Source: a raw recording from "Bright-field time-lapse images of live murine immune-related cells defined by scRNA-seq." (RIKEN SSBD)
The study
The depositors filmed single live mouse cells in bright field, then isolated each with an automated cell picker and profiled it by single-cell RNA sequencing, which gave its type. One set covers three cell lines (T cell, leukemia, hematopoietic progenitor); another covers primary blood CD4+ T, CD8+ T and B cells.

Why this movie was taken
It is one of many recordings linking a cell's label-free appearance over time to its sequenced type. This cell was assigned to the T cell line; the three lines were apparently imaged as a mixture (inferred from the file name). No treatment, stimulus or control is recorded; medium, temperature and substrate are unknown. Nikon Ti2-E inverted microscope, 20x objective, one focal plane. Grey levels are optical contrast and depend on focus; there is no reporter. 30 frames, 1 min apart, 0 to 29 min. The field is 32 x 32 µm, enlarged 4x from 100 x 100 pixels (0.08 µm per pixel as shown), with fixed contrast and no frames dropped or averaged. The crop appears re-centred on the cell in each frame (inferred), so travel across the dish cannot be read. It was not selected for any event and may be uneventful.

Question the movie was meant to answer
What do the outline, shape and internal bright-field texture of this cell look like over 29 min, and do they change?

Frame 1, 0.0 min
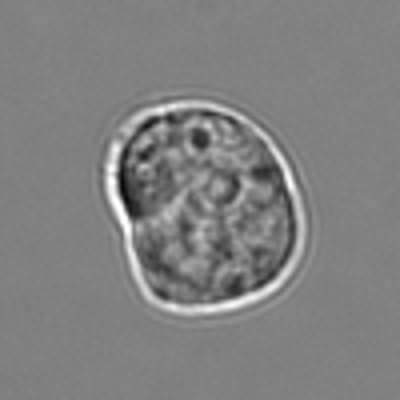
This is a single living mouse cell, later assigned by its transcriptome to a T cell line. Such lines proliferate continuously, and their cells carry a large nucleus, a modest cytoplasm with mitochondria, vesicles and lipid droplets, and a contractile actomyosin cortex beneath the membrane. In lymphocytes generally, cortical tension rounds the cell, while local actin assembly or cortical weakening pushes out protrusions or blebs. The recording asks how much outline and internal texture vary over half an hour, with no recorded stimulus; contrast comes only from refractive index and focus.

The cell now looks intact, with a continuous smooth edge and richly textured contents. At roughly 15 by 17 µm it is much larger than a resting T cell, as expected of a growing line. It is not fully round: a shallow notch on one flank sets off a broad lobe, so cortical tension or internal support is probably uneven there. The lobe holds smoother material and small granules, perhaps organelle-bearing cytoplasm, while the mottled larger portion may contain the nucleus. A compact round body near the lobe could be a lipid droplet or vesicle, and a central ring-like structure could be a nucleolus or vacuole. One frame cannot show whether the notch is an active constriction, a passing ruffle or a stable shape.

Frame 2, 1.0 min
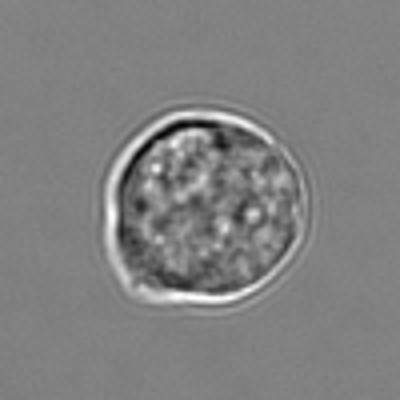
The cell has lost its two-part outline within a minute. The notch and lobe are gone and the profile is nearly circular, about 16 µm across, except for a small blunt corner on the margin and a shallow bulge with a thinner edge on the opposite side. The notch was therefore not a fixed shape. The actomyosin cortex may have evened out its tension and drawn the lobe in, with the corner and bulge as new local sites of actin-driven ruffling or weakened cortex.

The contents changed as much as the outline: the compact round body and central ring can no longer be recognised, and fine bright granules, probably vesicles or lipid droplets, are scattered through the cell. Organelle traffic alone would be unlikely to replace the whole pattern so quickly. More likely a loosely attached cell rolled or shifted through the focal plane, which could also hide the notch. Deformation and rotation probably both contribute, and one interval cannot separate them.

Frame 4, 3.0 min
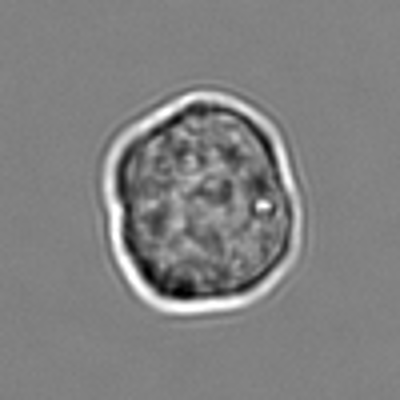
The T cell keeps remodelling its margin, putting out a protrusion and absorbing it within about two minutes. At 2 min the earlier corner and thin-edged bulge are gone, and a shallow, rough-textured bulge with a faint edge has formed on another part of the margin. By 3 min a blunt, strongly refracting corner stands in its place, and the cell is angular and slightly elongated, about 15.5 by 18 µm. The faint, rough edge suggests a thin actin-driven ruffle more than a smooth, rounded bleb. Actomyosin contraction probably then pulled it in, though neither protein is visible.

A small ringed bright body, probably a lipid droplet or vesicle, appears to stay on the same side of the cell throughout. If it is one body, a large roll is unlikely in this interval, favouring true deformation. Its sharper brightness and the thicker rim at 3 min could reflect a focus shift or a rounder, taller edge, so the textural change need not mean new contents.

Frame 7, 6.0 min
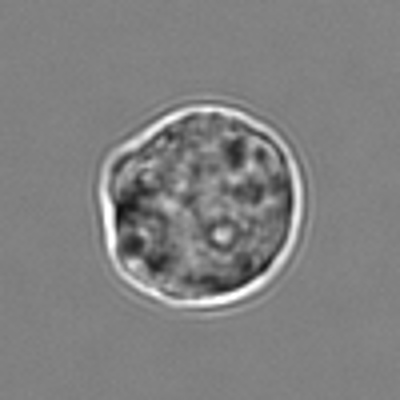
The T cell has pulled its elongated body back toward a sphere, about 16 µm across in both directions, while one flank keeps deforming. That flank forms a small blunt point at 4 min, a notch beside a low lobe at 5 min, and a broad shoulder over a flattened stretch by 6 min. The opposite margin stays comparatively smooth. Cortical actomyosin tension probably rounds the cell overall, while local actin assembly or cortical weakness repeatedly remodels the active side. This may be weak, transient polarity, but it does not show that the cell is migrating.

The bright body seen earlier stays near the smooth margin through 4 min, then becomes paler and less compact at 5 min. A ringed body lies about 4 µm further inward at 6 min. If it is the same droplet or vesicle, organelle transport or a partial roll could have moved it; it could also be another body entering focus. The thinner rim favours some change in focus or tilt, so the altered texture does not establish a change in contents.

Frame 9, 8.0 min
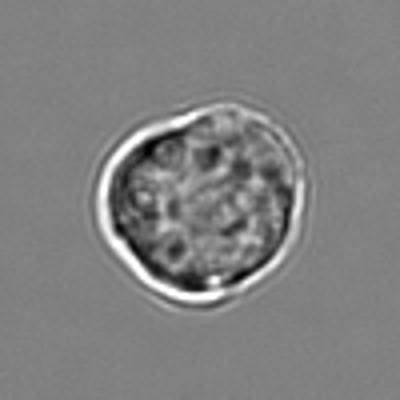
The T cell stops deforming its formerly active flank and pushes out a different part of its margin. By 7 min the broad shoulder has been absorbed, leaving only a shallow, uneven dent lower on that flank. By 8 min the flank is largely smooth, while a low bulge about 10 µm wide has formed on the previously smooth far side. This weakens my earlier suggestion of weak polarity: either the site of protrusion moves around the cortex, or the cell rolled and carried it there.

The bulge has a faint, thin edge beside a strongly refracting rim elsewhere, so a whole-cell focus shift alone would not explain it. It is probably a thin, actin-driven ruffle or a broad, shallow bleb where the cortex gave way; contrast alone cannot decide.

The ringed body stays in place but pales at 7 min and cannot be recognised at 8 min, when a bright granule lies at the margin. Near the formerly active flank, however, a bright granule at 7 min is matched by a small ringed body in the same place at 8 min. If they are one body, a large roll is unlikely and the bulge is a true deformation, with refocusing or local movement replacing much of the other texture.

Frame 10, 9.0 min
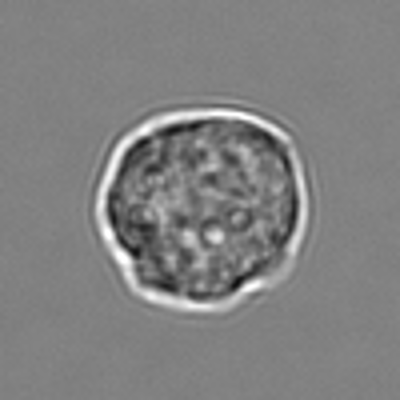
The T cell draws most of its broad bulge in within a minute and deforms a different stretch of margin. The bulge's site is now a low, blunt shoulder under a more even rim, so cortical actomyosin tension has probably flattened it, although a roll could have turned it out of profile. About a quarter-turn away, a smaller, faint-edged protrusion roughly 4–5 µm wide has appeared beside a bright indentation. Its low contrast suggests a thin ruffle, but a shallow bleb remains possible. On the opposite flank, a slight kink has deepened into a notch, setting off a low lobe between the two dents. The cell stays about 16–17 µm across, so this is local remodelling without obvious swelling or shrinkage.

Two ringed bodies, probably droplets or vesicles, now lie well inside the cell, while the bright marginal granule is gone. If one is that granule, it moved about 3.5 µm, slow enough for motor transport. A similar granular cluster stays near one flank, arguing against a large in-plane rotation, but rolling or refocusing could still explain the new texture.

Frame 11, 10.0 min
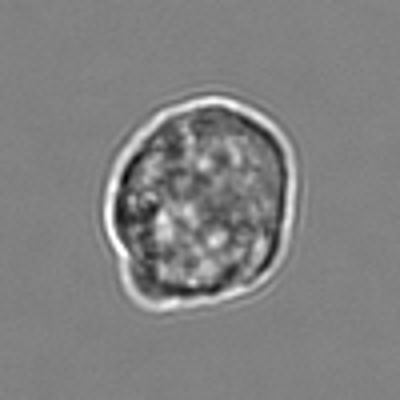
The T cell pushes the low lobe beside its notch outward while its faint-edged protrusion ceases to be distinct. The notch stays in place and sharpens, and beyond it the lobe now forms a rounded corner about 5 µm wide, with a bright rim and few granules inside. A smooth, granule-poor lobe next to a constriction fits a bleb, where cortical tension elsewhere drives fluid cytoplasm through a weak stretch of cortex. An actin-filled protrusion that excludes organelles would look similar.

At the other dent, the indentation has smoothed out and the margin has become a continuous, strongly refracting curve. The thin protrusion was probably drawn in or filled with cytoplasm. The cell is now about 15 by 17 µm, longer toward the lobe, so this looks like redistribution rather than growth.

The brighter ringed body and the flank's granular cluster stay roughly in place, arguing against a large roll. The other ring is no longer distinct and further bright bodies appear, which a modest tilt or focus change could explain.

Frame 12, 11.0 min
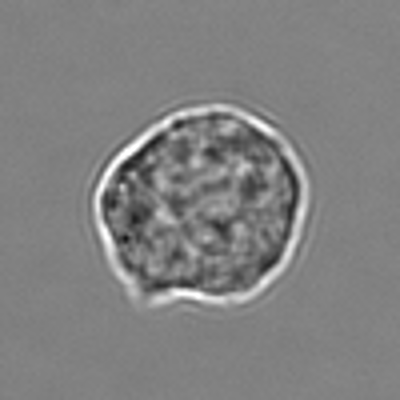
The T cell draws its lobe back in within a minute, and its body spreads sideways. The notch has smoothed into the flank, and the 5 µm lobe is reduced to a faint tip roughly 2 µm across beside a newly concave stretch of margin. Blebs in other cells typically retract within a minute or two, as actin and myosin reassemble beneath the membrane. This timing fits that but does not exclude withdrawal of an actin-filled protrusion. The pale tip is probably a thin remnant or a new ruffle, and the concavity could reflect local contraction or slack, buckled cortex.

The cell's long axis has changed: it is now about 17 µm wide and 16 µm high, so its contents were probably redistributed rather than lost, though height is unseen. A granular cluster remains near the same flank, and a pale ringed body lies close to the earlier bright one, arguing against a large roll. Several other bright bodies have dimmed or disappeared, which a small tilt or focus shift could explain.

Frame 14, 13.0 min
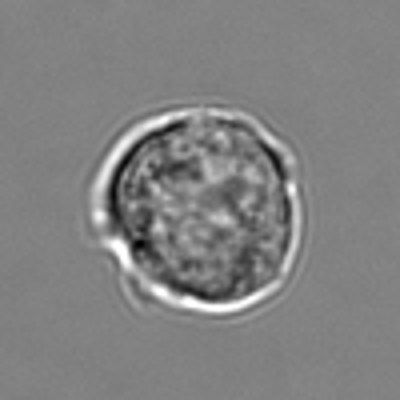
The T cell's interior divides into two clear zones while its outline changes little, and the cell then rounds up with a thin fold on one flank. At 12 min the tip and concave margin are gone and the cell measures about 18 by 16 µm. A curved internal boundary, with shallow kinks where it meets the margin, sets off a darker, granular cap 3–4 µm deep. That flank has moved outward by only about 0.1 µm relative to the cell's centre, and it already held dark granules at 10 and 11 min. The cap is therefore more likely organelle-rich cytoplasm beside the nucleus, now clearly in view, than a new protrusion. The boundary may be the nuclear edge, although a cortical fold or a constriction is also possible.

By 13 min the cell is nearly circular, about 16.5 µm across, and the boundary has gone. The cap's flank lies about 0.4 µm closer to the centre and has a thicker, softer rim ending at a sharp notch, with a faint flap beyond it; a small bump has formed on the opposite side. Cortical contraction probably rounded the cell slightly, leaving a thin overhanging fold or ruffle.

Dark granules remain along the same flank, which argues against a large roll. Individual bodies cannot be matched, and a ringed body seen at 12 min is lost by 13 min, so some tilt or refocusing probably contributed.

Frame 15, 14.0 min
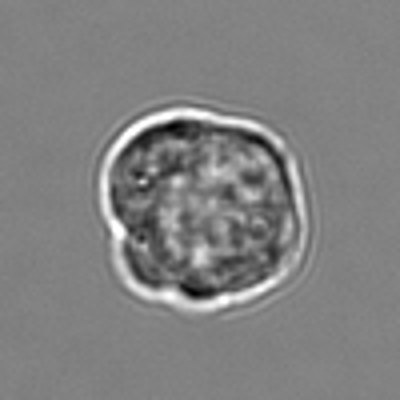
The T cell appears to push cytoplasm into the margin where it had only a faint flap, so that flank now carries a full lobe. The lobe is about 7 µm across its base, set between the notch, which stays in nearly the same place, and a new shallow dent. It has a dark, granular interior and a continuous rim, unlike the pale flap. Cortical tension elsewhere probably drove cytoplasm into the weakly supported stretch, or actin assembly extended the flap and contents followed. The persistent notch may be a local contraction or fold holding the base.

The thick, soft rim above the notch has thinned and the small opposite bump has flattened. Lower on that opposite side, a shallow, pale crescent has formed under a thin edge, probably another ruffle or early bleb. The cell remains about 16 µm across, so this looks like redistribution.

A dark spot stays beside the notch, arguing weakly against a large roll, but a sharp bright granule has appeared and most other texture has changed, so tilt or refocusing probably contributes.

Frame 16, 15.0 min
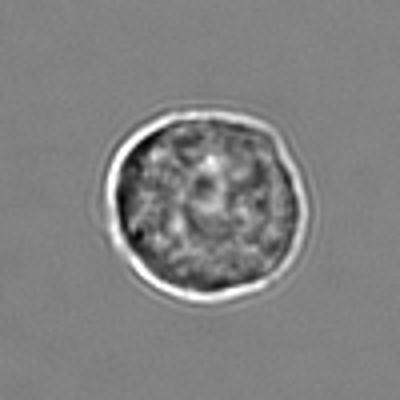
The T cell absorbs its granular lobe within a minute and rounds up almost completely. The notch that had held its place for two minutes is reduced to a faint kink, and the shallow dent and the pale crescent on the opposite side are gone. Cortical actomyosin tension probably evened out around the cell, pushing the lobe's contents back into the body. The persistent notch was therefore a temporary constriction or fold. The profile narrows from about 16.5 by 16 µm to 16 by 15 µm, more likely because the cell became taller as it rounded than because it lost volume, though height is unseen. One new shallow dent, with a blunt shoulder above it, marks the upper flank opposite the former lobe.

A dark spot stays beside the old notch, which argues weakly against a large roll. The sharp granule has vanished, and a pale ring about 3 µm across with a dark centre now lies centrally; it could be a vacuole or nucleolar region brought into focus by tilt or rounding.

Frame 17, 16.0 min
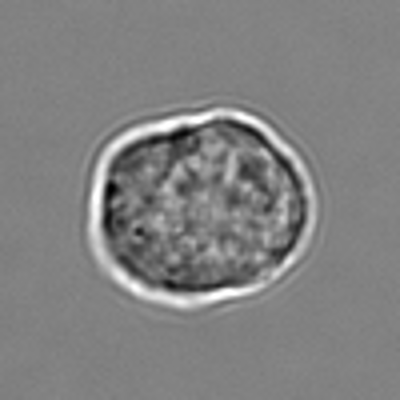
The T cell reverses its rounding and spreads sideways, extending both the flank that had just absorbed the granular lobe and the flank opposite. Its profile widens from about 16 to 18 µm while the other dimension grows only slightly, each flank lying about 0.8 µm further from the cell's centre. The rim is thicker and softer, so focus may have shifted, but the dark interior edge has moved outward too, and the area inside it is about 13% larger, which supports real widening. The cell probably flattened as cortical tension eased or redistributed; with height unseen, swelling cannot be excluded.

The dark spot, if the same body, now lies about 1.5–2 µm further from the nearby margin. That favours cytoplasm filling the broadened flank over a whole-cell roll. The old kink is gone, the opposite upper dent has nearly smoothed out, and a new shallow concavity has formed along the top, perhaps from local contraction or buckled cortex.

The pale central ring has vanished, arguing against a lasting vacuole fixed in this plane. A streak about 3 µm long has appeared, possibly a mitochondrion or membrane fold.

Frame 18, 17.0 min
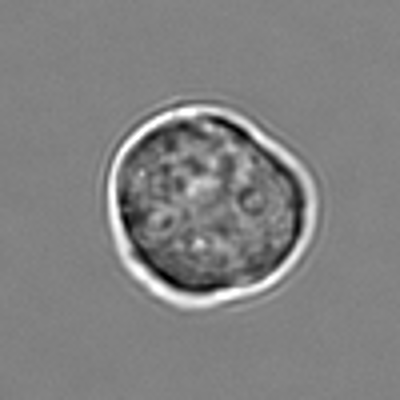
The T cell draws both widened flanks back in and becomes rounder, reversing the sideways spread within a minute. Each flank retracts by about 0.7 µm toward the cell's centre and the width falls from about 18 to 16.5–17 µm, while the height stays near 16 µm. The cell probably became taller as cortical tension recovered; this quick reversal argues against sustained swelling. The top concavity has filled out into a smooth arc, and a shallow concavity has formed on the upper far flank above a rounded shoulder. The likely cause is another local shift in cortical contraction or support, although a roll could also have moved the dent.

A dark-centred oval body lies about as far from one retracting margin as the earlier dark spot did. If it is the same body, nearby cytoplasm was carried inward with the cortex. A dark-rimmed ring about 2–2.5 µm across, possibly a vacuole or nucleolus, has appeared near the opposite flank. The streak is gone and the texture largely replaced, so tilt or refocusing probably contributed.

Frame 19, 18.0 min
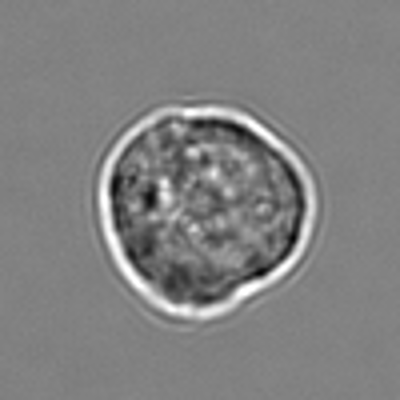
The T cell pushes out its lower flank into a broad, low lobe as the margin beside it draws in. A slight kink there has deepened into a concavity, and the edge next to it has moved outward by about 0.7–0.9 µm. Dark, granular material now reaches close to that edge, so cytoplasm has probably flowed into the bulge, driven by cortical tension elsewhere, while local contraction or a fold holds its base. The upper far concavity has nearly filled out, and a small new kink marks the top.

The profile has grown modestly both ways, from about 16.5 by 16 µm to 17 by 17 µm. Slight flattening is likelier than swelling, given the earlier reversals, but height is unseen.

A small pale ringed body lies about 1 µm from the earlier dark-rimmed ring, which would argue against a large roll if they are the same body. Near the opposite flank, a sharp dark body beside bright granules replaces the oval body; tilt, refocusing or organelle movement could explain this.

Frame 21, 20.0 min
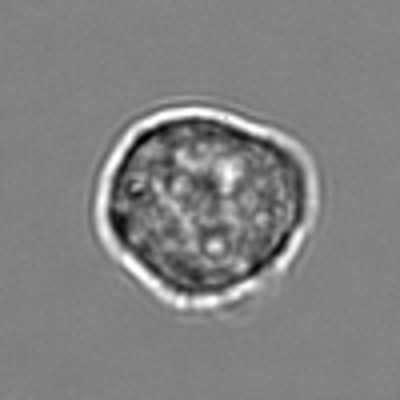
The T cell draws its lower lobe back in, then sends a thin flap from nearly the same stretch of margin. At 19 min the lobe is lower, its concavity shallower, and the outline has become angular, with a small pale cap between kinks at the top. By 20 min that cap is a smooth arc, leaving a flattened stretch beside a rounded, soft-rimmed upper shoulder. The cell now measures about 17 by 16 µm, so cortical tension has probably redistributed its contents.

The flap spans roughly 6–7 µm near the former concavity and interrupts the bright rim, while the dark cell edge continues behind it. With no visible organelles, it is probably an actin-driven ruffle, though a shallow bleb lying partly out of focus would look similar.

A streak, perhaps a mitochondrion or nuclear fold, and a small body near the far flank stay roughly in place from 19 to 20 min, favouring local deformation over a large roll. A bright body newly visible in the lower half may have entered focus.

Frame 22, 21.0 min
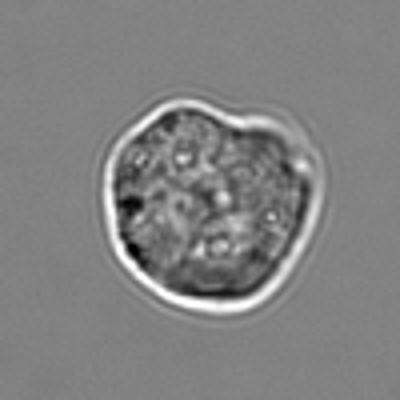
The T cell withdraws its thin flap and raises a pale cap about a quarter-turn away, on the shoulder that was rounded a minute ago. The flap's site now has a smooth, continuous rim, so the cortex there has probably regained support. The cap spans roughly 6–7 µm and is only about 1–2 µm deep, with a smooth outer edge and the dark cell edge still visible behind it. That fits an early bleb, where membrane lifts off the cortex and fluid enters before organelles, though a thin actin ruffle remains possible. A bright spot at one end of the cap could be a granule or a fold focusing light.

Beside the cap, the flattened stretch has sharpened into a notch, perhaps by local contraction, and a blunt corner rises beyond it. Width stays near 17 µm while height grows from about 16 to 17 µm, suggesting redistribution more than swelling.

A bright body in the lower half and a smaller one near the cap's flank stay roughly in place, arguing against the flap simply having rotated there. The streak is gone, so some tilt or refocusing probably contributed.

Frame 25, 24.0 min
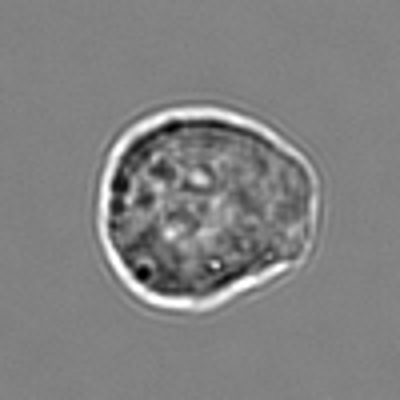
The T cell absorbs its pale cap and reinforces that margin, then pushes out the adjoining flank. By 22 min the notch has flattened and the cell is oval, about 17.5 by 15.5 µm, with a dark arc still separating a thin pale sliver from the body. The cap was probably being drawn in or filled with cytoplasm. At 23 min a faint, streaked point emerges roughly 5 µm further along the margin; the streaks could be folds or a ruffle. By 24 min it has broadened into a smooth lobe about 8–9 µm across, with a thin rim, few granules and a sharp corner at its base.

The lower margin beside the lobe has become slightly concave, so contraction there may have helped drive cytoplasm forward. The lobe could be a broad bleb or an actin-filled protrusion.

A round dark body, probably a droplet or vesicle, stays near the opposite flank from 22 to 24 min, and a small ringed body lies near the lower margin at 22 and 24 min. Both favour local deformation over a large roll. At 23 min a broader pale disc lies about 2 µm from that ringed body's place and may be the same body, shifted and out of focus. Other texture changes greatly, so some tilt or refocusing remains likely.

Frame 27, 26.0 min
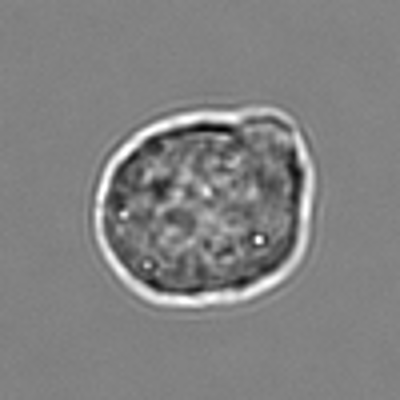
The T cell absorbs its broad lobe and then pushes a smaller one out of the adjoining margin. By 25 min the lobe has a thicker, continuous rim and granules inside, and the sharp corner at its base has blunted, as if the cortex had been rebuilt and cytoplasm had mixed in. The flank still bulges a minute after the lobe was seen, longer than the roughly 50 s from expansion to retraction measured for blebs in Arp3-depleted mouse cytotoxic T cells (PMC7028084), which leaves room for an actin-supported protrusion. A thin-rimmed corner forms on the opposite upper flank but smooths out by 26 min. The lower concavity also fills out by then, so the contraction or fold there was temporary.

At 25 min a faint arc lies outside the rim, about where a pale lobe stands by 26 min. This lobe is roughly 4–5 µm wide, thin-edged and pinched at both ends, which fits a young bleb, though a ruffle that filled with cytoplasm remains possible. Overall size stays near 17.5 by 16 µm, favouring redistribution.

Granules near both flanks hold their places from 25 to 26 min, arguing against a large roll. A bright ringed body now sits where the dark one was, probably the same droplet at a different focus.

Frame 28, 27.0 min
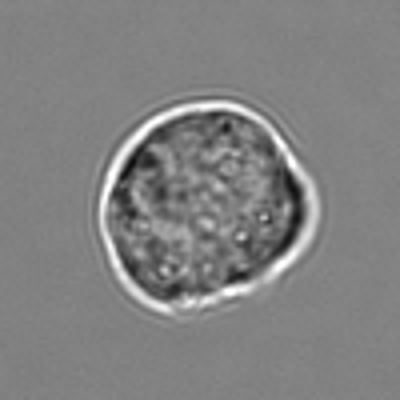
The T cell absorbs its young lobe within a minute and restores a smooth, continuous rim along that stretch, a lifetime that fits a small bleb whose cortex has been rebuilt but does not exclude a withdrawn ruffle. Below it, the flank is now flattened to slightly concave and leads into a broad, blunt shoulder. The lower margin has also drawn in slightly beside a frayed patch of rim about 2 µm wide, perhaps a fold or the start of a ruffle.

Width stays near 17.5 µm while the other dimension grows from about 16 to 17 µm. Cortical tension has probably redistributed cytoplasm, with slight flattening likelier than swelling.

Small bodies near three parts of the margin have shifted by about 1.5 µm. If they are the same droplets or vesicles, their directions fit a modest in-plane turn of roughly 10–20°, which could have carried an existing corner into the new shoulder. The bright ringed body is now one of two, so its identity is uncertain, and some refocusing probably contributed to the changed texture.

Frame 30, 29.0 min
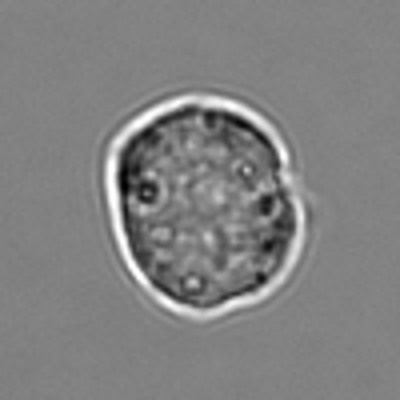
The T cell sharpens its blunt shoulder into a point, then pulls that flank inward and lengthens along the other axis. At 28 min the point ends in a small hooked tip, while the frayed lower rim has become smooth. By 29 min a notch with a faint smear outside it replaces the point, and the cell is about 2.5 µm narrower there. Local actomyosin contraction probably drew the point in, leaving a ruffle remnant or fold partly out of focus. The body is now about 16 by 18 µm, consistent with redistributed cytoplasm, although height is unseen.

A dark body near the opposite flank stays put from 28 to 29 min, weighing against a continued in-plane turn. Its centre brightens and other bodies change contrast, so focus or tilt probably contributes.

Over 29 min, the cell repeatedly changes outline within a minute or two without a lasting protrusion, division or obvious rupture. Its texture changes too, but the focal plane leaves true internal rearrangement uncertain.

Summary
This T cell line cell holds its contents under a cortex whose actomyosin tension probably rounds it, while local cortical weakness or actin assembly lets parts of the margin push out. No molecule was labelled, so this mechanism is inferred. Over 29 min the cell cycled between near-round and irregular outlines. It lost its initial notch and lobe by 1 min, raised a broad bulge at 8 min and drew most of it in by 9 min. A lobe grew at 10 min and was mostly withdrawn by 11 min. A granular lobe at 14 min gave way to a compact, nearly round form at 15 min. The cell widened at 16 min and reversed this at 17 min. A thin flap appeared at 20 min, a pale cap at 21 min, and lobes on adjoining margin at 24 and 26 min. A point at 28 min became a notch by 29 min. The cell stayed about 15–18 µm across and intact, without dividing or keeping any single protrusion.

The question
The movie answers clearly for outline and only partly for texture. The cell is roughly round, with a mostly continuous, strongly refracting rim, and its margin typically shifts by about 0.5 µm (root mean square) per minute. Examples are the notched shape at 0 min, small dents and a faint protrusion at 9 min, near-roundness at 15 min, a flap at 20 min and an elongated, notched profile at 29 min. The interior is mottled, with granules, ringed bodies and dark spots. Its fine pattern one minute apart is scarcely more alike than 12 minutes apart, yet some bodies hold their places over one or two intervals, and dark, granular material stays on broadly the same side from 8 to 18 min. Large rolls therefore do not explain every change. With one focal plane, organelle movement cannot be separated from tilt and refocusing. Restless margins do not mark the T cell line: of three sister T line cells one barely changed, one moved about as much as this cell and one about twice as much, while a progenitor cell was similar and a leukemia cell quieter.

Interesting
1. The protruding site shifts around the margin early on, but from 16 min the cell most often bulges toward one side, broadly opposite the flank where dark granular material lay from 8 to 18 min. This could reflect weak polarity, with organelles gathered behind a preferred protruding side, or cortical weakness spreading sideways from 21 to 26 min. Confidence is moderate for the bias and low for the cause, since successive frames are not independent. Imaging F-actin, myosin and the nucleus in three dimensions, with a fiducial on the cell surface, would separate this from rolling.

2. Some protrusions start pale and thin-edged, then gain granules or a thicker rim within one to three minutes (flap to lobe at 13–14 min; lobe at 24–25 min). This resembles bleb expansion and cortical repair, but filled ruffles look similar. In mouse cytotoxic T cells, blebs appeared only when Arp3 was depleted and took about 19 s to expand and 32 s to retract (PMC7028084); in other cells retraction takes 1–2 min (PMC4632591). One-minute frames cannot follow such a cycle, so confidence is low. Faster membrane and F-actin imaging, with myosin or Arp2/3 inhibition, would test it.

3. The cell widened from about 16 to 18 µm and largely recovered between 15 and 17 min, with its projected area rising about 15% and then falling about 9%. This could mean brief flattening as cortical tension changed. Projected area tracks rim thickness through the movie, so focus may contribute, although the inner edge moved too. Isolated human T cells squeezed through a pipette take 1–5 min to round up passively (PMC10225623), but those deformations were far larger. Confidence is moderate for the widening and low for its cause. Volume and height measurements during myosin inhibition could distinguish flattening from swelling.

